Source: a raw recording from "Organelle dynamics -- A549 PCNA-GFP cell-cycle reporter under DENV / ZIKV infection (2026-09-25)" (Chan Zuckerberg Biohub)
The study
Live A549 human lung adenocarcinoma cells, endogenously tagged with PCNA-GFP, were left uninfected or infected with Dengue or Zika virus at MOI 5 (70,000 cells seeded per well) and imaged in 3D on the mantis label-free and light-sheet microscope. There are 33 fields per condition, one well each.

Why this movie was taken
It is one uninfected control field (well C2), not chosen for what it shows, so it may be uneventful. Left panel: PCNA-GFP fluorescence (white), a reporter of DNA replication foci and S phase. Right panel: label-free phase of the same field, one plane. 91 frames, 30 min apart, from 3 h to 48 h after the other wells were infected; 0.227 µm per pixel. No virus was added here and no channel marks infection. The fluorescence is a projection that may not span the cells' whole depth, reduced in size, with gamma 0.55; the brightest parts can saturate. Contrast is fixed, with no correction for bleaching, drift or focus. Fields of one well can overlap, so they are not independent replicates.

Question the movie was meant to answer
Without virus, how do the PCNA signal, the cells and their cell-cycle state behave over about 45 h, as a baseline for the infected wells?

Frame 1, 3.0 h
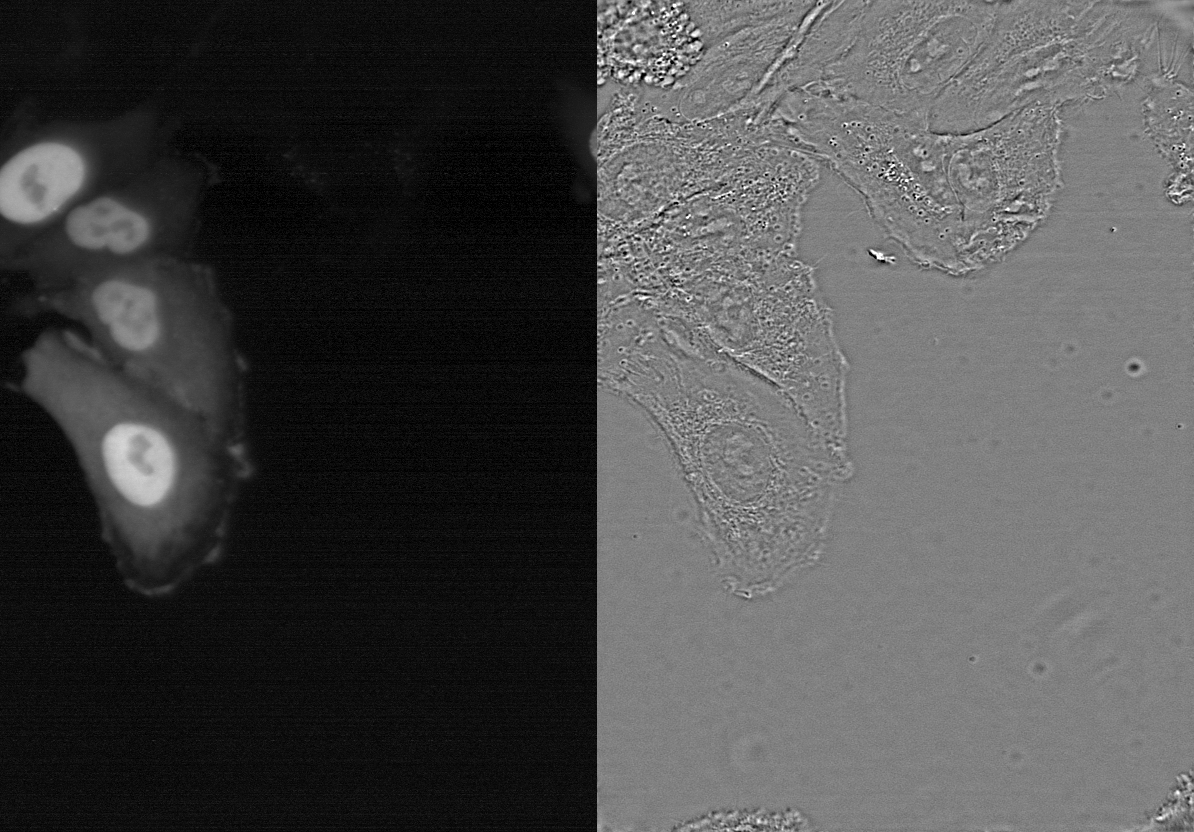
These are A549 lung epithelial cells at the free edge of a sparse colony, carrying GFP on PCNA, the ring-shaped clamp that holds DNA polymerases on their template. PCNA normally spreads through the nucleoplasm in G1 and G2, gathers at replication sites in S phase (fine foci early, larger ones late), and disperses through the cell when the nuclear envelope breaks down in mitosis. With no virus added, this field asks how cycling, movement and survival proceed on their own.

At the start, four cells show clear nuclear PCNA that spares the nucleoli, with weaker signal filling their cytoplasm. Two nuclei are bright and smoothly oval; two are dimmer and lobed. None of these four shows distinct foci, so G1 or G2 is likely, though fine early-S foci could be blurred in this projection. A fifth tagged nucleus, mostly cut off by the opposite margin, looks mottled and may be replicating. Brightness alone cannot separate the phases, because reporter level may differ between cells. Indeed, several spread cells visible only by phase, with intact nuclei and nucleoli, have almost no GFP; they probably lack or silence the tag, so their cycle cannot be read from PCNA.

The cells are flat and attached, with small ruffles where they border open substrate, which leaves room to migrate and divide. No tagged cell is in mitosis. Granular, compact cells at the field margins may be rounded or dying.

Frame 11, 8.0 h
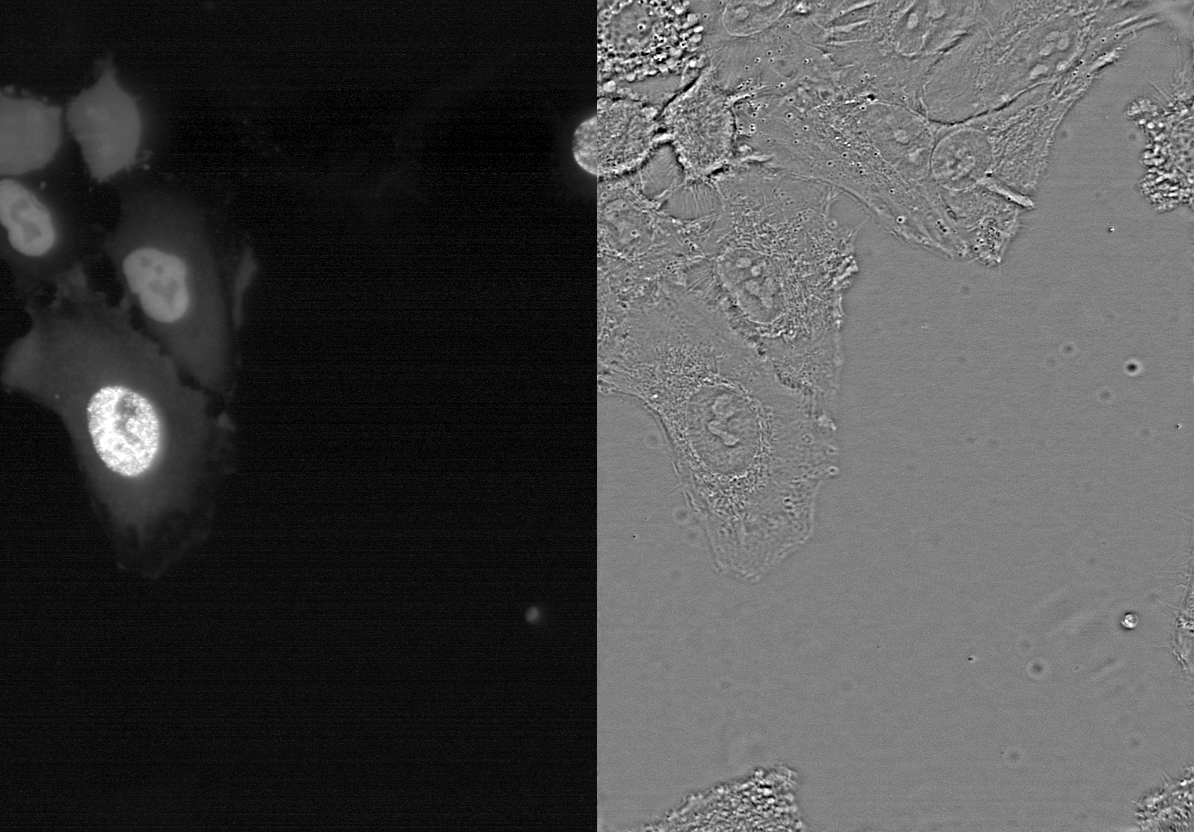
Three tagged cells have now shown their cell-cycle phase. The lower bright cell entered S phase between 4.0 and 4.5 h: its even nuclear PCNA broke abruptly into many bright foci, as clamps were loaded at firing replication origins, so it had been in late G1. The foci begin patchy and fill the nucleus more finely and evenly by 8.0 h. The nucleus also brightens while the cytoplasm loses about a third of its signal, so the nuclear-to-cytoplasmic ratio rises from about 4.5 to 10, probably because PCNA is imported and retained on chromatin.

The upper bright cell was instead in G2. Its larger, intact nucleus at 7.0 h is gone at 7.5 h, when the cell has rounded on retraction fibres with PCNA throughout; two compact daughters follow at 8.0 h, before nuclear re-import has clearly begun. Similar brightness thus hid opposite ends of the cycle. Gaps open around the pair, probably mainly because the rounding mother pulls away from its neighbours.

A tagged cell at the opposite margin is already replicating: its nucleus is speckled with a bright rim at 4.5 to 6.0 h and holds larger rim and internal clusters at 8.0 h, fitting progress from mid toward late S. The two dimmer, lobed nuclei stay focus-free, so they are not visibly replicating.

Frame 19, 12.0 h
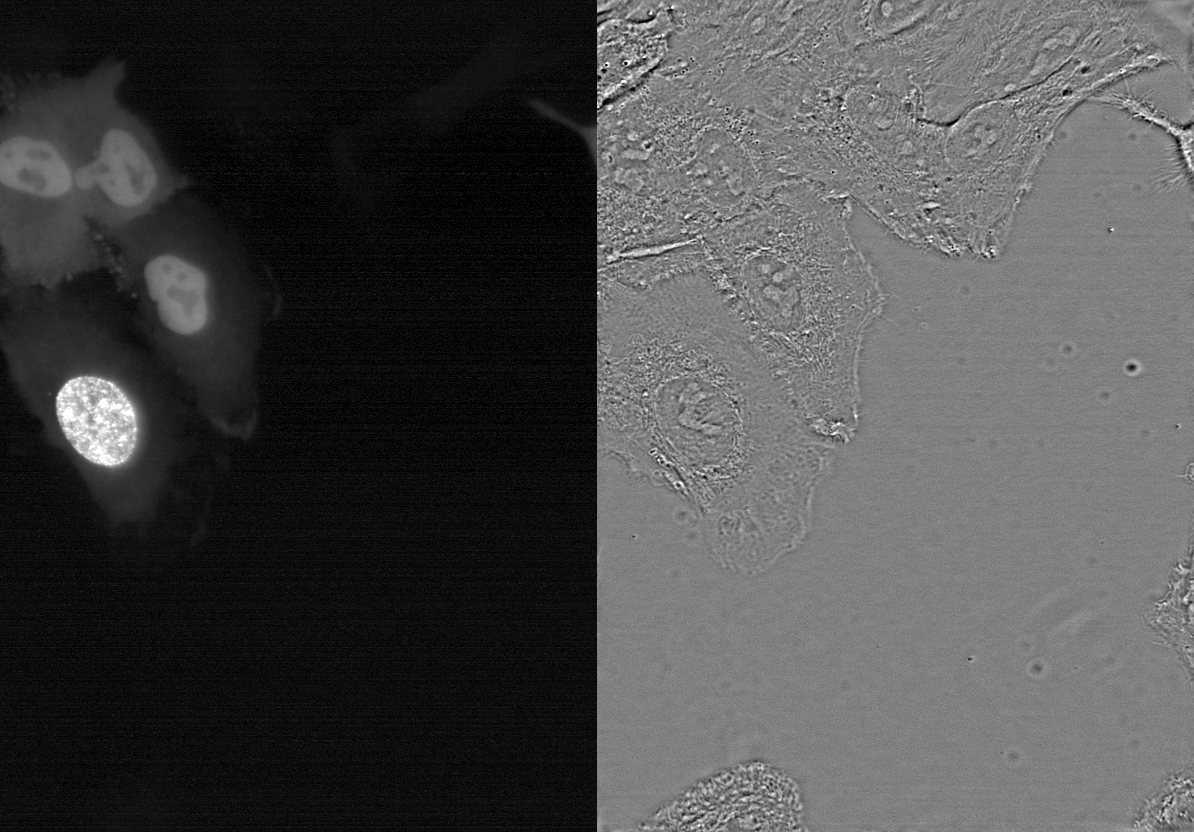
The two daughters have rebuilt their nuclei and entered G1. PCNA, still diffuse at 8.0 h, concentrates in their nuclei at 8.5 h and clearly outlines nucleoli by 9.0 h, as reformed envelopes import it and rRNA transcription presumably resumes. The cells flatten and help close the surrounding gaps. One daughter's nucleus develops a lobe toward its sister, clearest at 11.5 to 12.0 h; this could be a chromatin-bridge remnant or simple mechanical deformation.

The replicating cell remains in S phase at least 7.5 h after onset. Its foci coarsen and fill more of the nucleus, including regions previously dim near nucleoli, suggesting mid-S or later as domains that fire later take over.

The tagged cell at the opposite margin finishes S phase. Its late clusters are sparse by 9.5 h, and its nuclear PCNA is even from 10.0 to 11.5 h, marking G2. At 12.0 h the spread cell has drawn back on retraction fibres, leaving one thin process, and PCNA now fills that process, so the nuclear envelope has probably opened and the cell is rounding for mitosis about 2 h after S phase.

One dim nucleus has migrated out of view; the other has stayed focus-free since 3.0 h without dividing, favouring long G1 or quiescence over ordinary G2, while its cell ruffles and pushes into open substrate.

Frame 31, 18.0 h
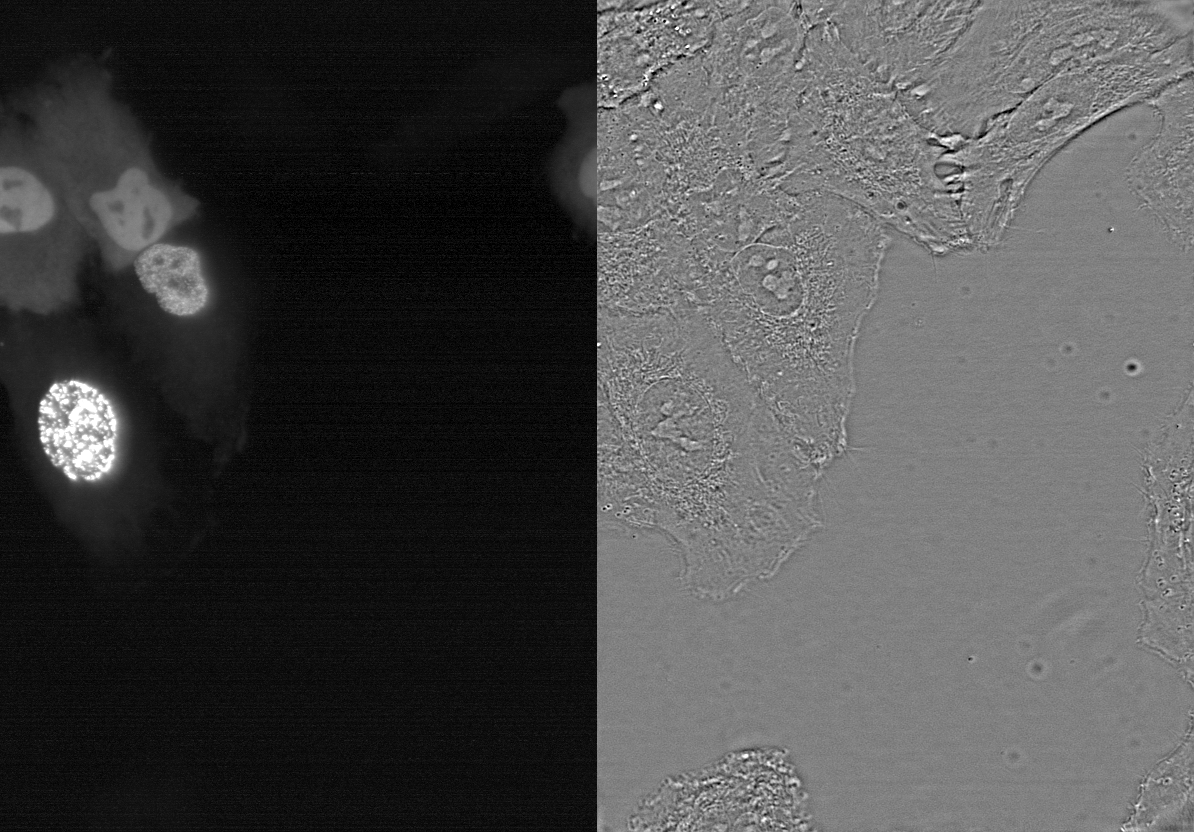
The focus-free cell at the colony edge has entered S phase, so its earlier state was G1 (or a reversible pause before replication), not lasting quiescence. Its nuclear PCNA is even at 13.0 h and shows sparse foci at 14.0 h. Patchy clusters follow at 14.5 to 15.0 h, then finer foci filling the nucleus by 16.0 to 18.0 h. This repeats the first cell's onset, as clamps probably load at early origins and more domains then fire.

That first cell is now probably in late S, about 13.5 h after onset. Its dense foci resolve into fewer, larger clusters, many at the nuclear rim, where late-replicating heterochromatin commonly lies.

Both daughters remain focus-free in G1 about 10 h after division. The lobed nucleus absorbs its knob into an angular outline with no visible tether, favouring deformation, though a resolved bridge remains possible.

The tagged cell at the opposite margin passes through mitosis. It is a smooth sphere filled with diffuse PCNA at 12.5 h and blebs at 13.0 h. By 13.5 to 14.0 h a new nucleus inside the blebbing body is concentrating PCNA, and the cell is spread by 15.0 h. The order of replication, even nuclear PCNA, dispersal and re-import makes mitotic exit far likelier than a dying cell's blebbing, although only one daughter lies clearly in view.

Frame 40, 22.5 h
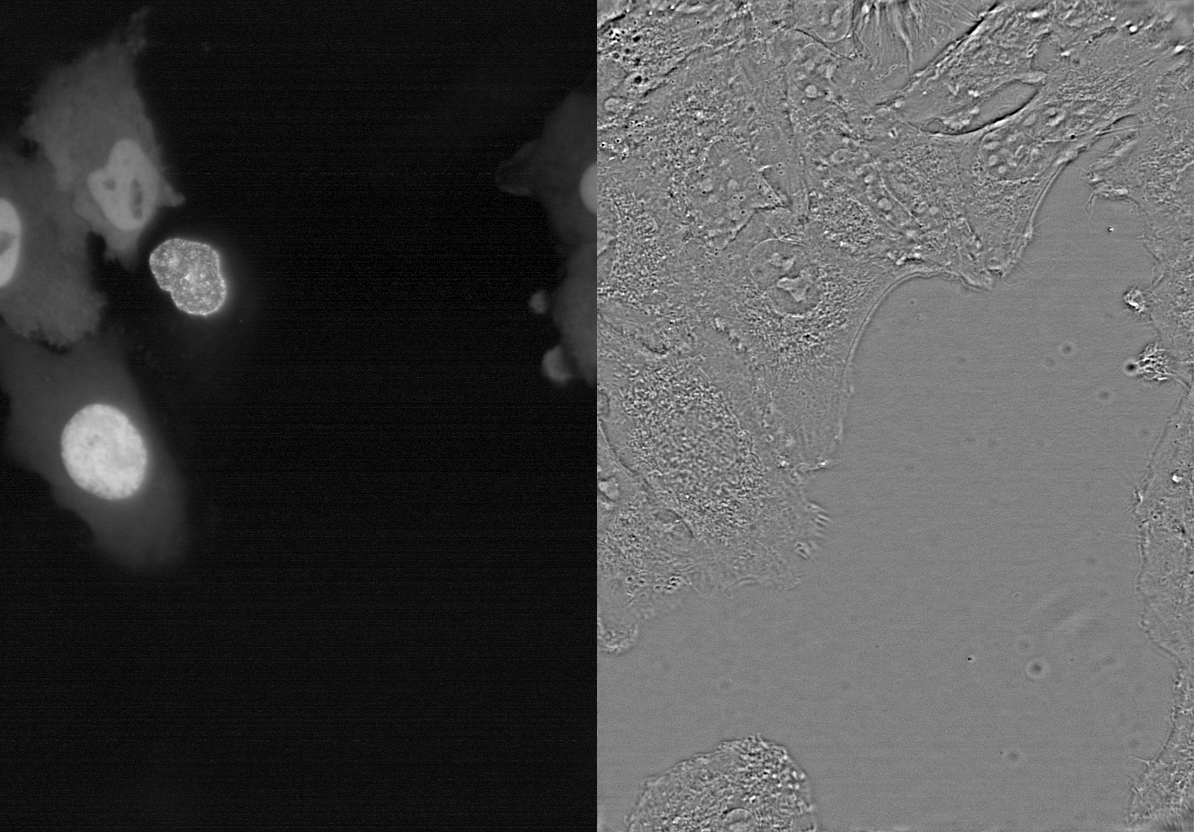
The first replicating cell has finished S phase, crossed G2 and is now probably in prophase, close to nuclear envelope breakdown. Its late clusters are still bright at 19.0 h, only a few remain at 19.5 h, and PCNA is even by 20.0 h, as clamps unload once the last domains are copied. S phase thus lasted about 15.5 h. Nucleoli stay clear until 22.0 h, but by 22.5 h they vanish in both fluorescence and phase. PCNA is also brighter in the cytoplasm and weaker in the nucleus, suggesting that the envelope is beginning to leak.

The colony-edge cell, about 8.5 h after onset, is probably entering mid-S: its foci sharpen along the nuclear rim and in internal clusters. Both daughters remain focus-free in G1, about 14.5 h after division.

The barely labelled neighbours are dividing too. One is a sphere on retraction fibres at 18.5 h and a blebbing pair at 19.0 h; the cell beside it rounds at 20.0 h and becomes two blebbing bodies by 20.5 h; a third rounds at 21.5 h and is blebbing by 22.0 h, probably also at division. The first two spheres carry faint diffuse GFP, so those cells express a little tag. At the opposite margin, a second tagged cell ruffles into view at 20.5 h and meets the first by 22.5 h.

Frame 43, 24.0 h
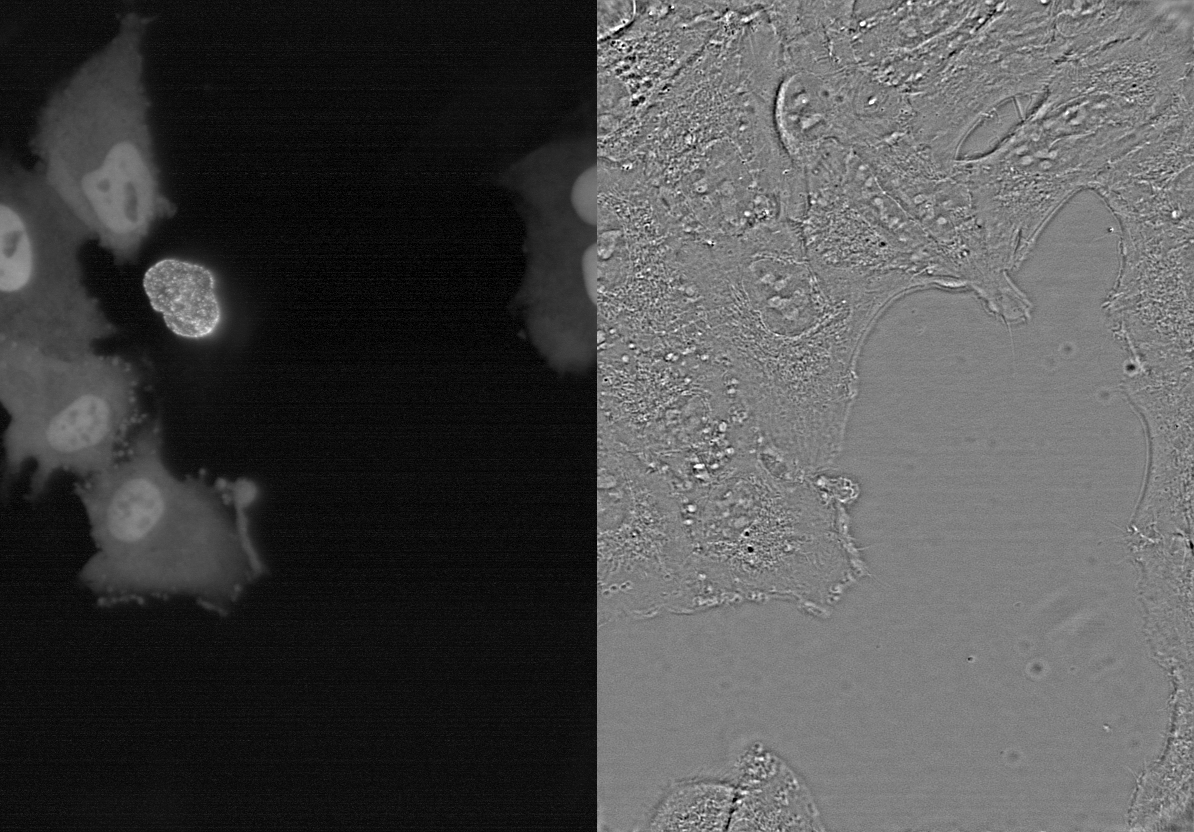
The first replicating cell has divided, which confirms the prophase reading. By 23.0 h it is a sphere with PCNA spread throughout, because the nuclear envelope is gone. A darker bar across it is probably the metaphase plate, as condensed chromosomes carry no loaded clamps. Retraction fibres still tie it to its old footprint. By 23.5 h two blebbing daughters lie on either side of the former plate, roughly along the fibre axis. In other cells, such fibres help orient the spindle and guide respreading. The blebs, probably from a contractile cortex weakly held to the membrane, have mostly gone by 24.0 h as both cells flatten. Their nuclei meanwhile re-import PCNA and regain dark nucleoli, entering G1. The cell took about 3 h from the end of S phase to metaphase, and about 19 h from S onset to division.

The colony-edge cell still replicates at rim and internal clusters, about 10 h after onset. The older daughters remain focus-free. At the opposite margin two focus-free nuclei now show, one in each of the two tagged cells that have met there; they may be sisters from the earlier division, but their link is out of view.

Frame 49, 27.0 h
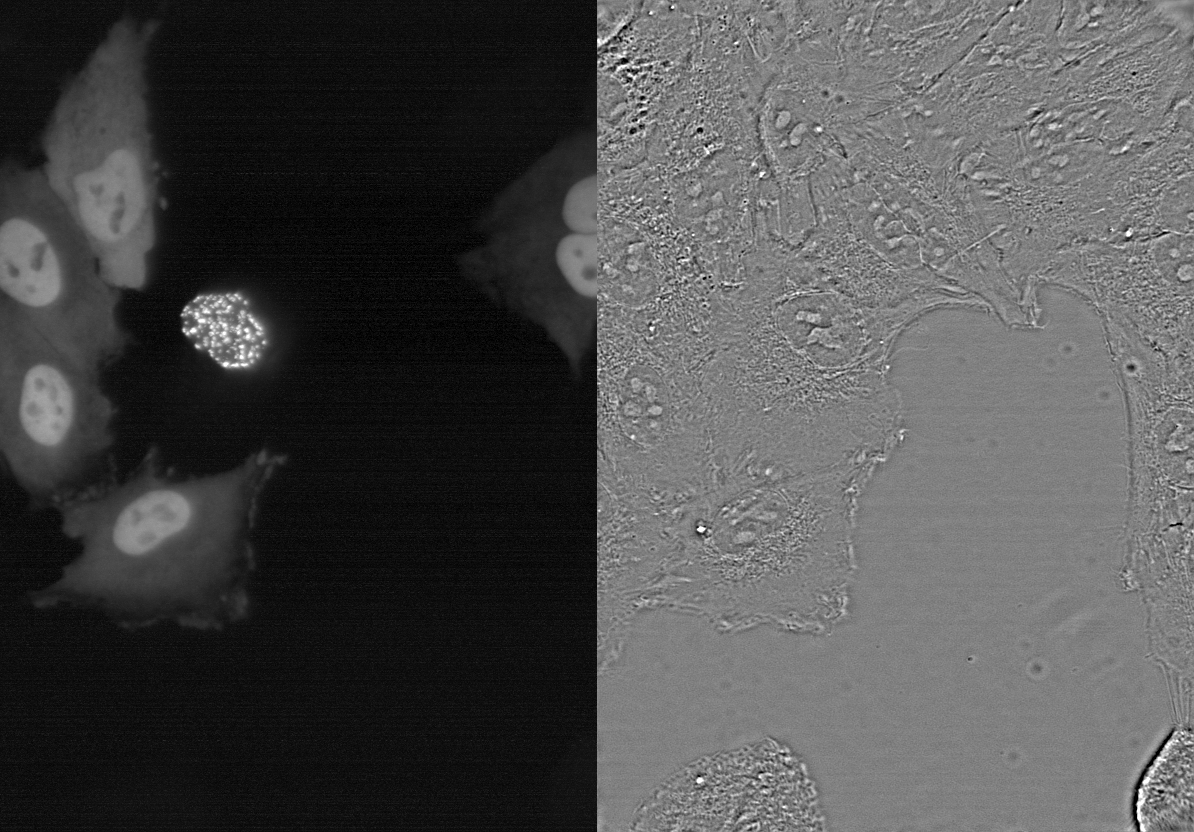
The colony-edge cell moves from mid into late S phase, about 13 h after onset. At 24.0 h its PCNA forms dense, fine foci with a bright rim; from 25.5 h these resolve into fewer, larger clusters, and by 27.0 h bright clusters stand apart in a darker nucleus. Clamps probably now concentrate on late-firing heterochromatic domains. The signal between clusters falls only about 15 to 20% after 25.0 h, so this looks more like clamps gathering onto fewer sites than loss of most free PCNA; in HeLa cells the bound-to-free ratio stays nearly constant through S phase (PMC4725372). The cell migrates into open substrate while replicating.

The new daughters settle into G1. Their nuclei enlarge and brighten, consistent with continued PCNA import and chromatin decondensation, and the lower one's several small nucleoli give way to fewer, larger ones, probably by fusion. One daughter packs against its neighbours; the other ruffles at the free edge. The older pair remains focus-free about 19 h after division, so its G1 is long.

At the opposite margin, the two tagged cells press together until their nuclei abut and no boundary can be made out between them. Nearby, a barely labelled cell rounds up on retraction fibres, perhaps entering mitosis.

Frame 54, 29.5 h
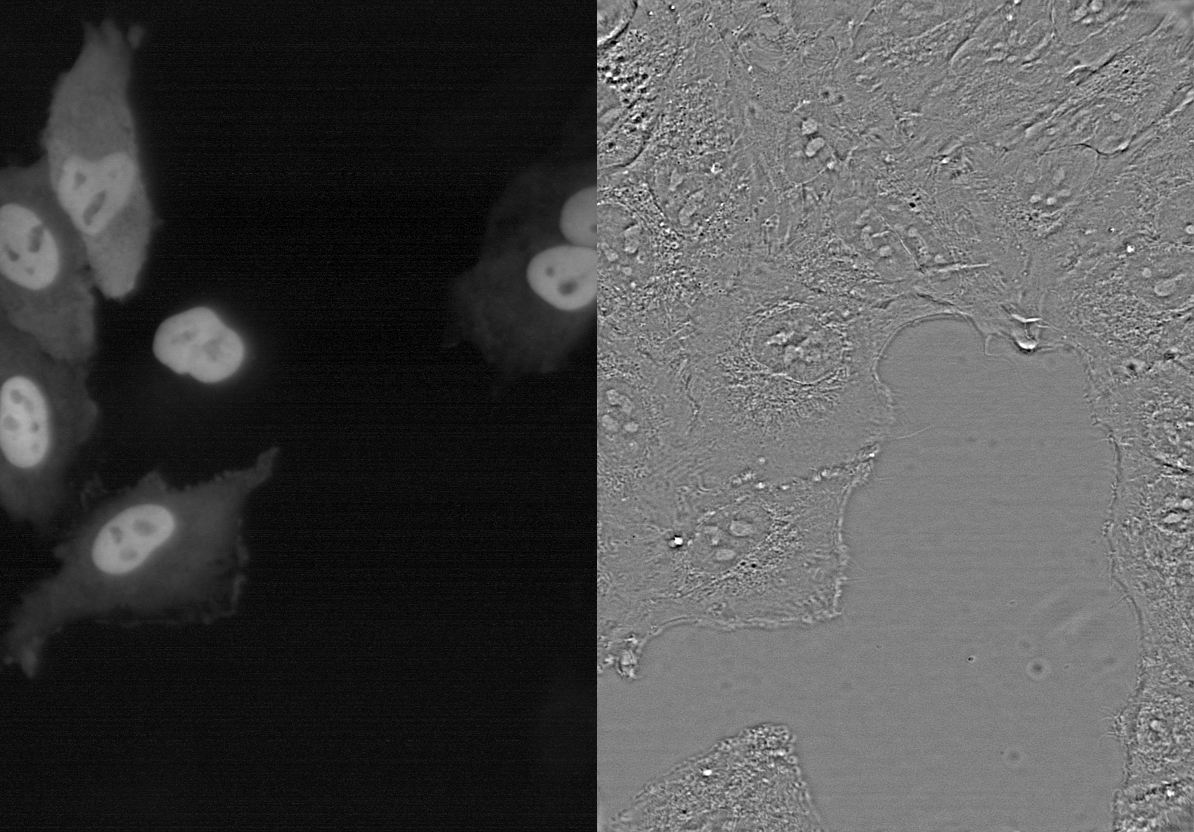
The colony-edge cell has finished S phase and entered G2. At 27.5 h fewer, larger clusters remain and diffuse nuclear PCNA rises between them; by 28.0 h the signal is even, with faint nucleoli. The level between clusters rises by about 60% from 27.0 to 28.0 h while total nuclear signal falls slightly, so clamps leaving the last sites probably refill the nucleoplasm; those sites held a substantial share of nuclear PCNA, but not most of it. S phase lasted about 14 h, close to the first cell's 15.5 h. Its nucleus is intact 1.5 h later, with very little cytoplasmic PCNA, unlike the G1 cells.

The barely labelled cell on retraction fibres was indeed in mitosis: it becomes two touching spheres at 27.5 h, and the cells there are flattening by 28.0 h. Another rounded cell farther up that margin at 28.0 h is gone from view by 28.5 h, so its division is unconfirmed.

Both daughter pairs stay focus-free, the older about 21.5 h after division. The younger pair's cytoplasm dims relative to its nuclei, probably through continued import. The two abutting tagged cells at the opposite margin also show no foci.

